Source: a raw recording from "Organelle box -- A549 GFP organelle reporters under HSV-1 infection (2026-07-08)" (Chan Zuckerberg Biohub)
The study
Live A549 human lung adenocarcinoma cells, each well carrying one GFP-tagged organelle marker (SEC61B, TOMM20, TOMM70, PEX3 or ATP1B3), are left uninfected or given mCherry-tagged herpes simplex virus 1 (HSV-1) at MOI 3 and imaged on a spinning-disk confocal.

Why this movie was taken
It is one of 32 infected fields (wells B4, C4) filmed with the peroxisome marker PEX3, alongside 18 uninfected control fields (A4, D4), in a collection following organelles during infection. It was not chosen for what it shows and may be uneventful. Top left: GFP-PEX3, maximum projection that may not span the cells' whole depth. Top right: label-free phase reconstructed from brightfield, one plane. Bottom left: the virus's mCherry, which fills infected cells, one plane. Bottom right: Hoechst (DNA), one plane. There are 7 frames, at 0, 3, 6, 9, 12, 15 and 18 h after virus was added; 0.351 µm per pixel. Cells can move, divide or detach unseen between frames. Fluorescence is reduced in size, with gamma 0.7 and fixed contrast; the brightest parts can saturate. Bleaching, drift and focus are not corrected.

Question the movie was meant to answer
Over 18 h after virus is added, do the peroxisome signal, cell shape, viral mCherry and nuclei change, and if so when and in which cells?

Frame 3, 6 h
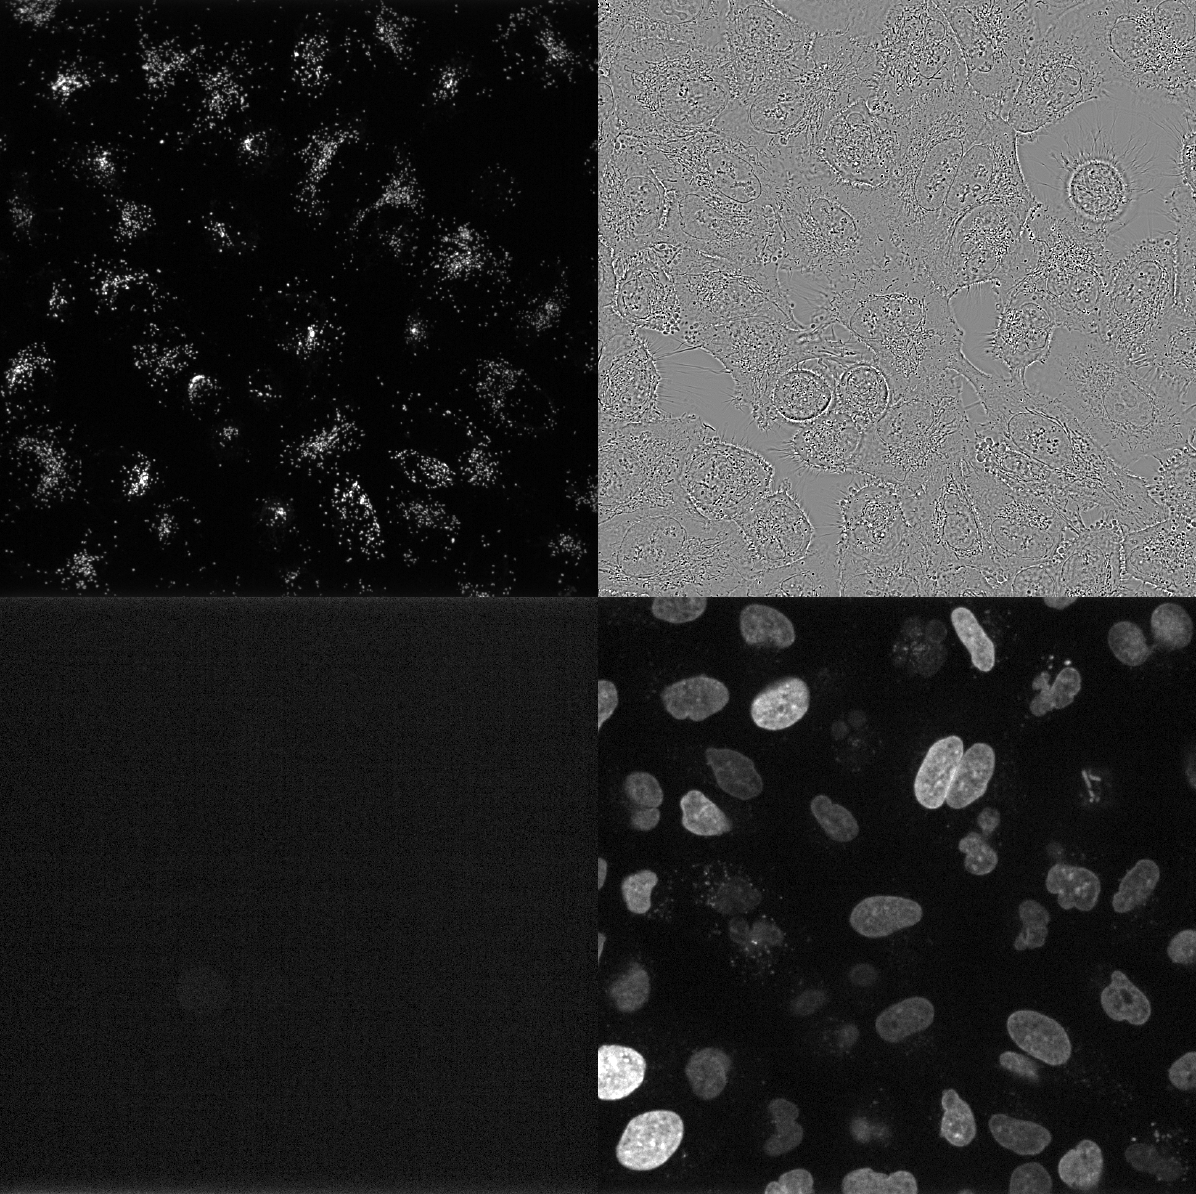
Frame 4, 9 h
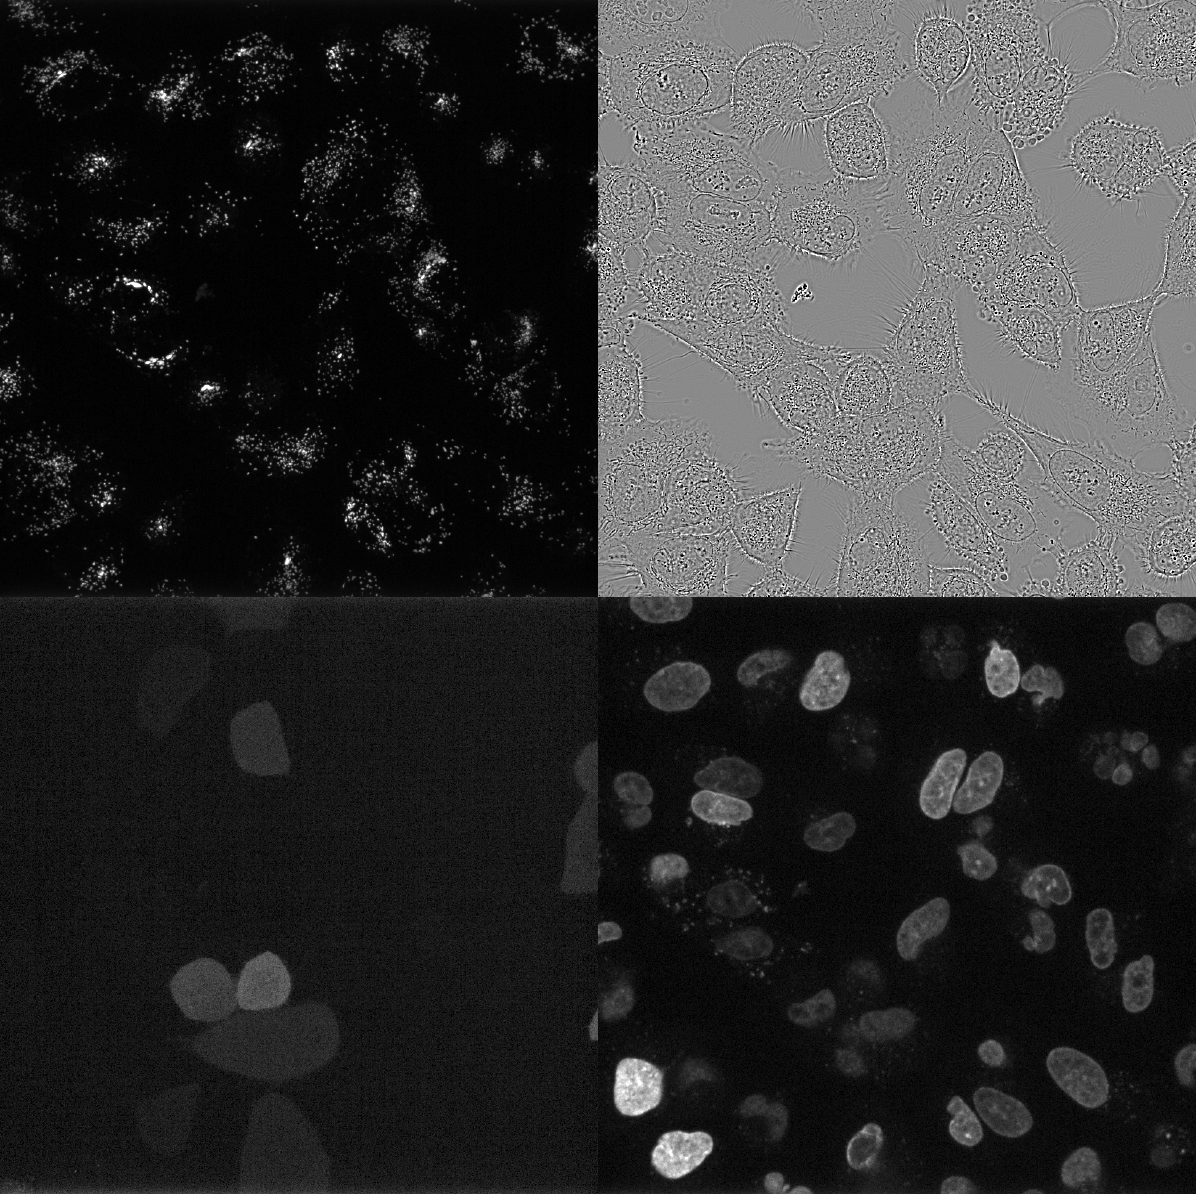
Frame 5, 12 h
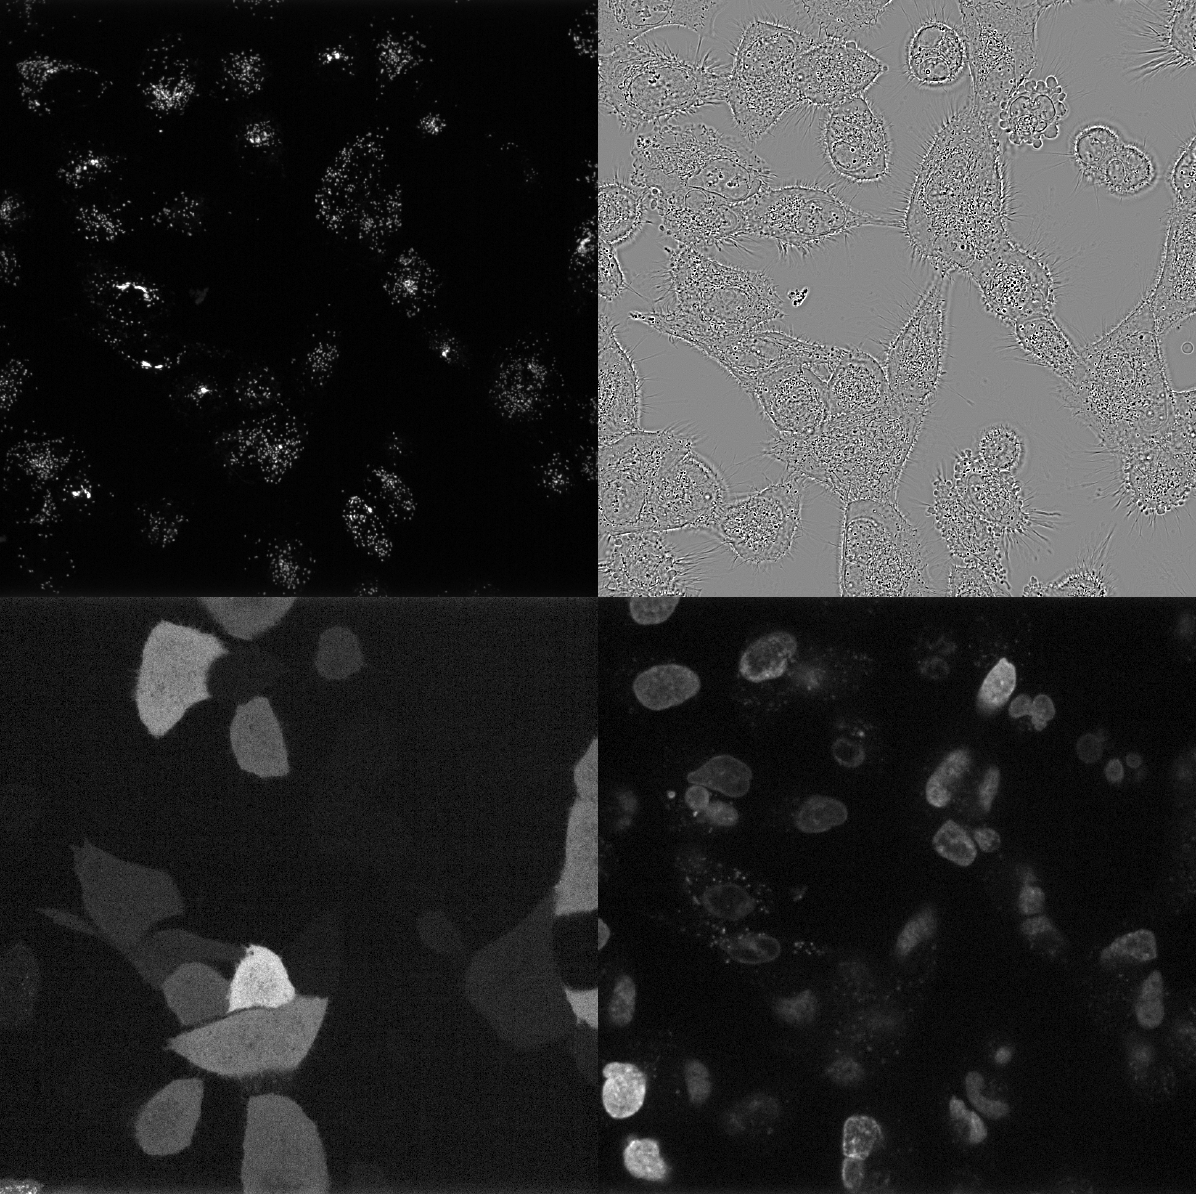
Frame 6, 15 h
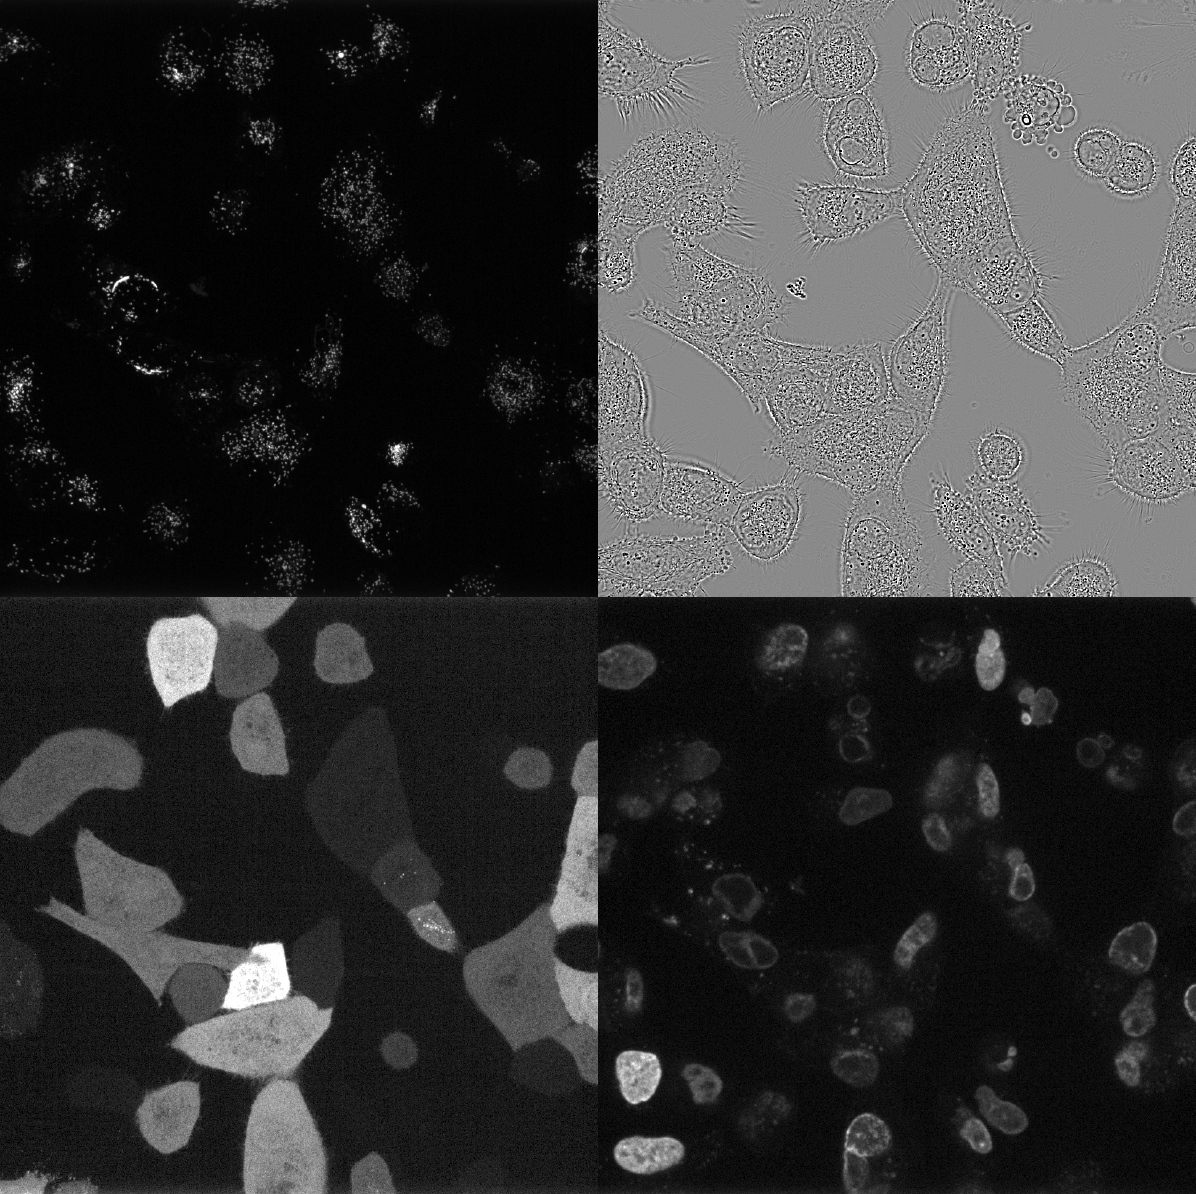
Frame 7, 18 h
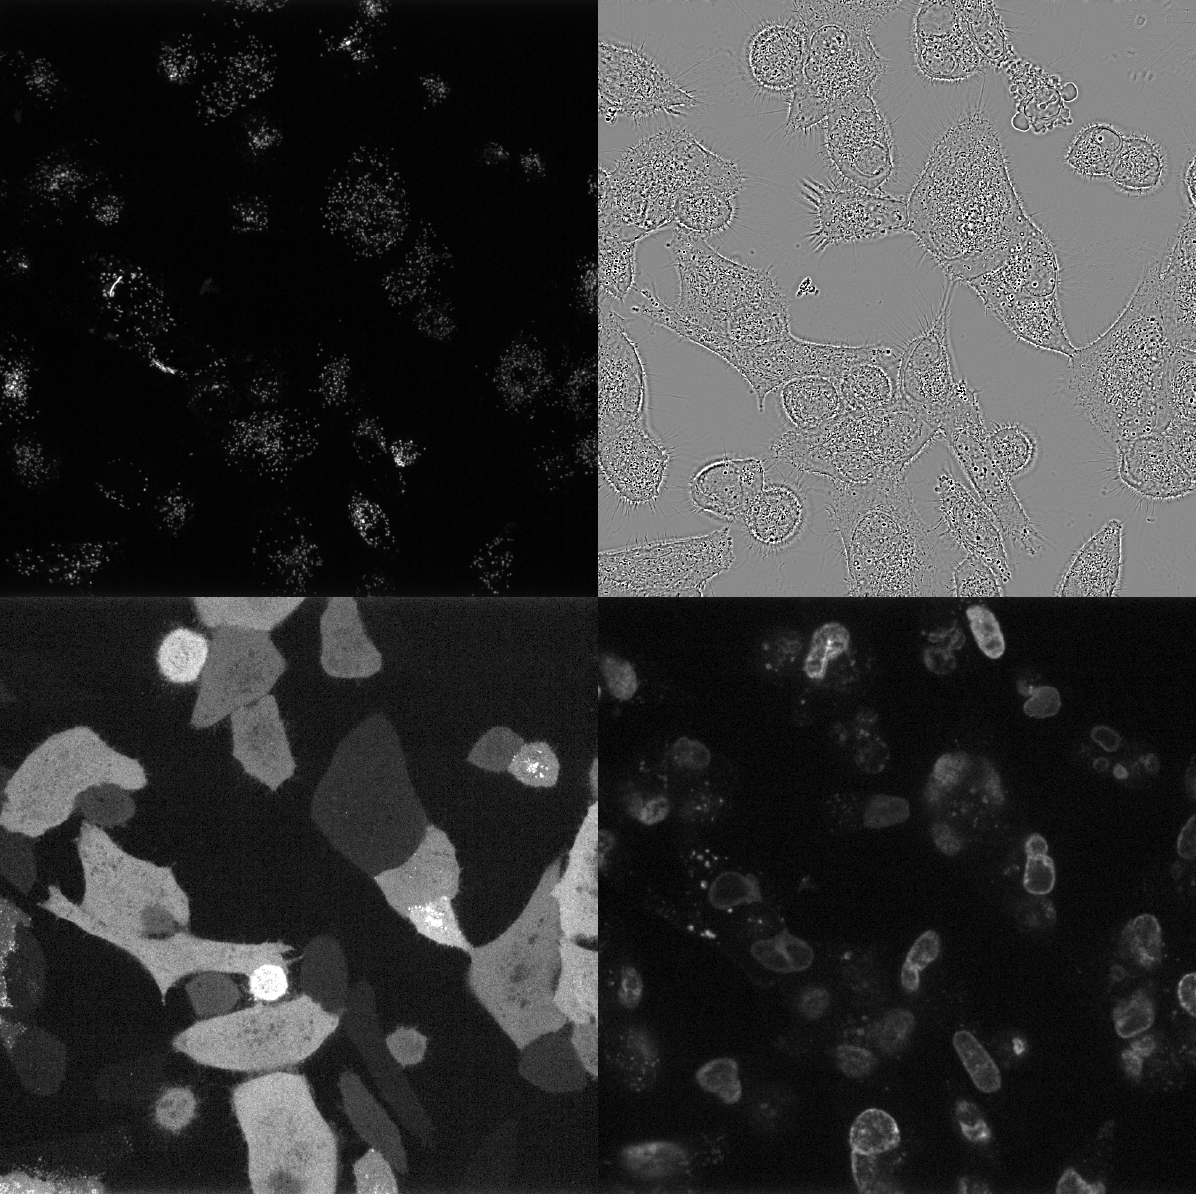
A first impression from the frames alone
PEX3 signal falls before most cells show viral reporter, opposite to the reported rise in peroxisomes. Measured in the notes: total PEX3 is about a quarter down at 6 h, when only one or two cells show mCherry, and ends at 35 to 40% of its start, while uninfected fields keep theirs and gain puncta. Other work reports HSV-1-induced peroxisome biogenesis. Inference: early host shutoff by incoming virus plus PEX3 turnover could deplete the marker while peroxisomes persist, or peroxisomes may really be lost. Cells rising beyond the projected depth could imitate either.

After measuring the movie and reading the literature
Peroxisome marker fades in herpes-infected cells
In all four herpes-infected fields checked, the projected glow of a peroxisome marker fell to 36-48% of its start by 18 hours while two uninfected fields kept theirs, and in the main field the fall began before most cells showed the virus's red reporter; whether peroxisomes, only the marker, or only what the projection captures is lost was not tested.

First, what is missing. Deciding between marker loss, peroxisome loss and geometry needs full-depth GFP per cell, cell height, a second peroxisome marker and a shutoff-deficient virus. None could be run here. The maximum projection could itself have produced part of the fall: retracting, thickening cells stack peroxisomes or push them beyond the projected depth. Field totals also exaggerate the contrast, because control fields gain cells.

What is seen: in 4 of 4 infected fields (two wells) projected PEX3 falls to 36-48% by 18 h; in 2 of 2 control fields it stays or rises. Stable nuclear counts, capping and background checks exclude cell loss, saturation and background. The main field is at .76 at 6 h, when one faint mCherry cell is visible, so the first reader's observation holds. Phase shows cells retracting at 6 h: the reporter is late, not the infection.

Per cell, the 6 h deficit is modest: .81 in 74 tracked infected cells against .91 in 31 controls, with one infected field level with one control, and one control as low per nucleus. The strong step is 6 to 12 h: .62 in 67 infected cells against 1.01 in 39 controls; medians separate in all four fields, although intervals of three overlap one control. Dense juxtanuclear clusters are lost in 4 of 4 fields; puncta are not reduced at 6 h in 3 of 4, but are down 28-38% at 18 h in 4 of 4.

Geometry contributes: PEX3 follows cell area in both groups, and over 0-6 h shrunken cells lose equally in both. It does not obviously suffice: 26 infected cells that did not shrink over 6-12 h fell to .65 while 24 such controls rose to 1.08. Over 3-9 h the same comparison overlaps.

The relation to the reporter is mixed. Cells with and without mCherry lose similar fractions over intervals, yet the first positive cells at 9 h hold less PEX3 in 4 of 4 fields.

Host shutoff is my best guess for the cause (about 40%), resting on published shutoff kinetics, not on any test here. Geometry (35%) and true peroxisome loss (20%) remain open.

The nearest opened paper states that HSV-1 increases peroxisome numbers; the primary study could not be opened. Different marker, quantity and possibly cells make this a tension, not a contradiction. I found no printed report of a PEX3 fall in HSV-1 infection, but proteomic tables were not seen. Full stacks, and the other tagged organelles in the same archive, would settle most of it.

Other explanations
(a) Geometry in the projection, about 35% as main cause and very likely a contributor: cells retract and thicken, so peroxisomes leave the projected depth or stack in z. For: PEX3 ratio tracks area ratio in infected (rho .30-.54) and control (rho .49-.67) cells; shrunken cells lose .63 in both over 0-6 h; a rounded cell at 6 h shows only dim blurred signal. Against: non-shrunken infected cells fall to .65 over 6-12 h while controls rise; late cells show resolved puncta across the nuclear disc. Outline area is not height, so not excluded.
(b) True peroxisome loss, about 20%: puncta fall 28-38% in 4 of 4 fields, and dimming frame 1 to 0.6 lowers the main count only to 2560, not 1816. But one marker only, and geometry hides puncta too.
(c) Bleaching, focus, saturation or cell loss alone, under 5%: controls share exposure and keep totals; capping and nuclear counts rule out the latter two.
(d) Well differences: only two wells per condition; control field totals are inflated by growth (D4 per nucleus falls to .73), so field totals exaggerate the contrast.

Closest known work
Nearest opened: PMC9366835. It states that HSV-1 increases peroxisome biogenesis and numbers, citing Jean Beltran 2018. Same virus and organelle, opposite direction; it is a number of peroxisomes, not projected GFP-PEX3 in live A549. Left as new: only the live, infection-associated fall of projected GFP-PEX3 in these A549 fields.
PMC6195127 (Jean Beltran 2018): tried, not in the open collection; cells, times and markers unchecked.
PMC7539533 (opened): HSV-1 time-course proteomics, 496 human proteins down over 2-fold, most change late; no passage on peroxisomes or PEX was returned; tables not seen, so PEX3 may be listed there.
PMC7925104 (opened): vhs degrades about 30% of cellular mRNA per hour to at least 8 h; no peroxisome imaging seen in passages read.
PMC7273502 (opened): only a peroxisome-fission GO term. PMC5320731 (opened): VP16 dampens peroxisomal MAVS signalling; no loss in passages read. PMC9262197 (opened): HSV-1 organelle tomography; no mention of peroxisomes. PMC4172262 (opened): PEX3-GFP import; no half-life in passages read.
Abstracts only: PMC7064786, PMC7251213 (HIV), PMC8874546 (flaviviruses), PMC11359511 (influenza): other viruses reduce peroxisomes.

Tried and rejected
Saturation, background choice and cell loss as causes: rejected. A clear per-cell deficit at 6 h in every field: not supported (B4_2 .89 against D4 .90). Loss independent of the reporter: not supported, mixed. Infection-specific dimming of single puncta: mixed between two measures. Tests that could not be run: full-depth integration, cell height, a second peroxisome marker, the other tagged organelles, vhs-null virus and inhibitors. Tracking kept only matched nuclei (8-33 per field and interval) and used Voronoi territories, so neighbours mix; bootstraps treat cells as independent.

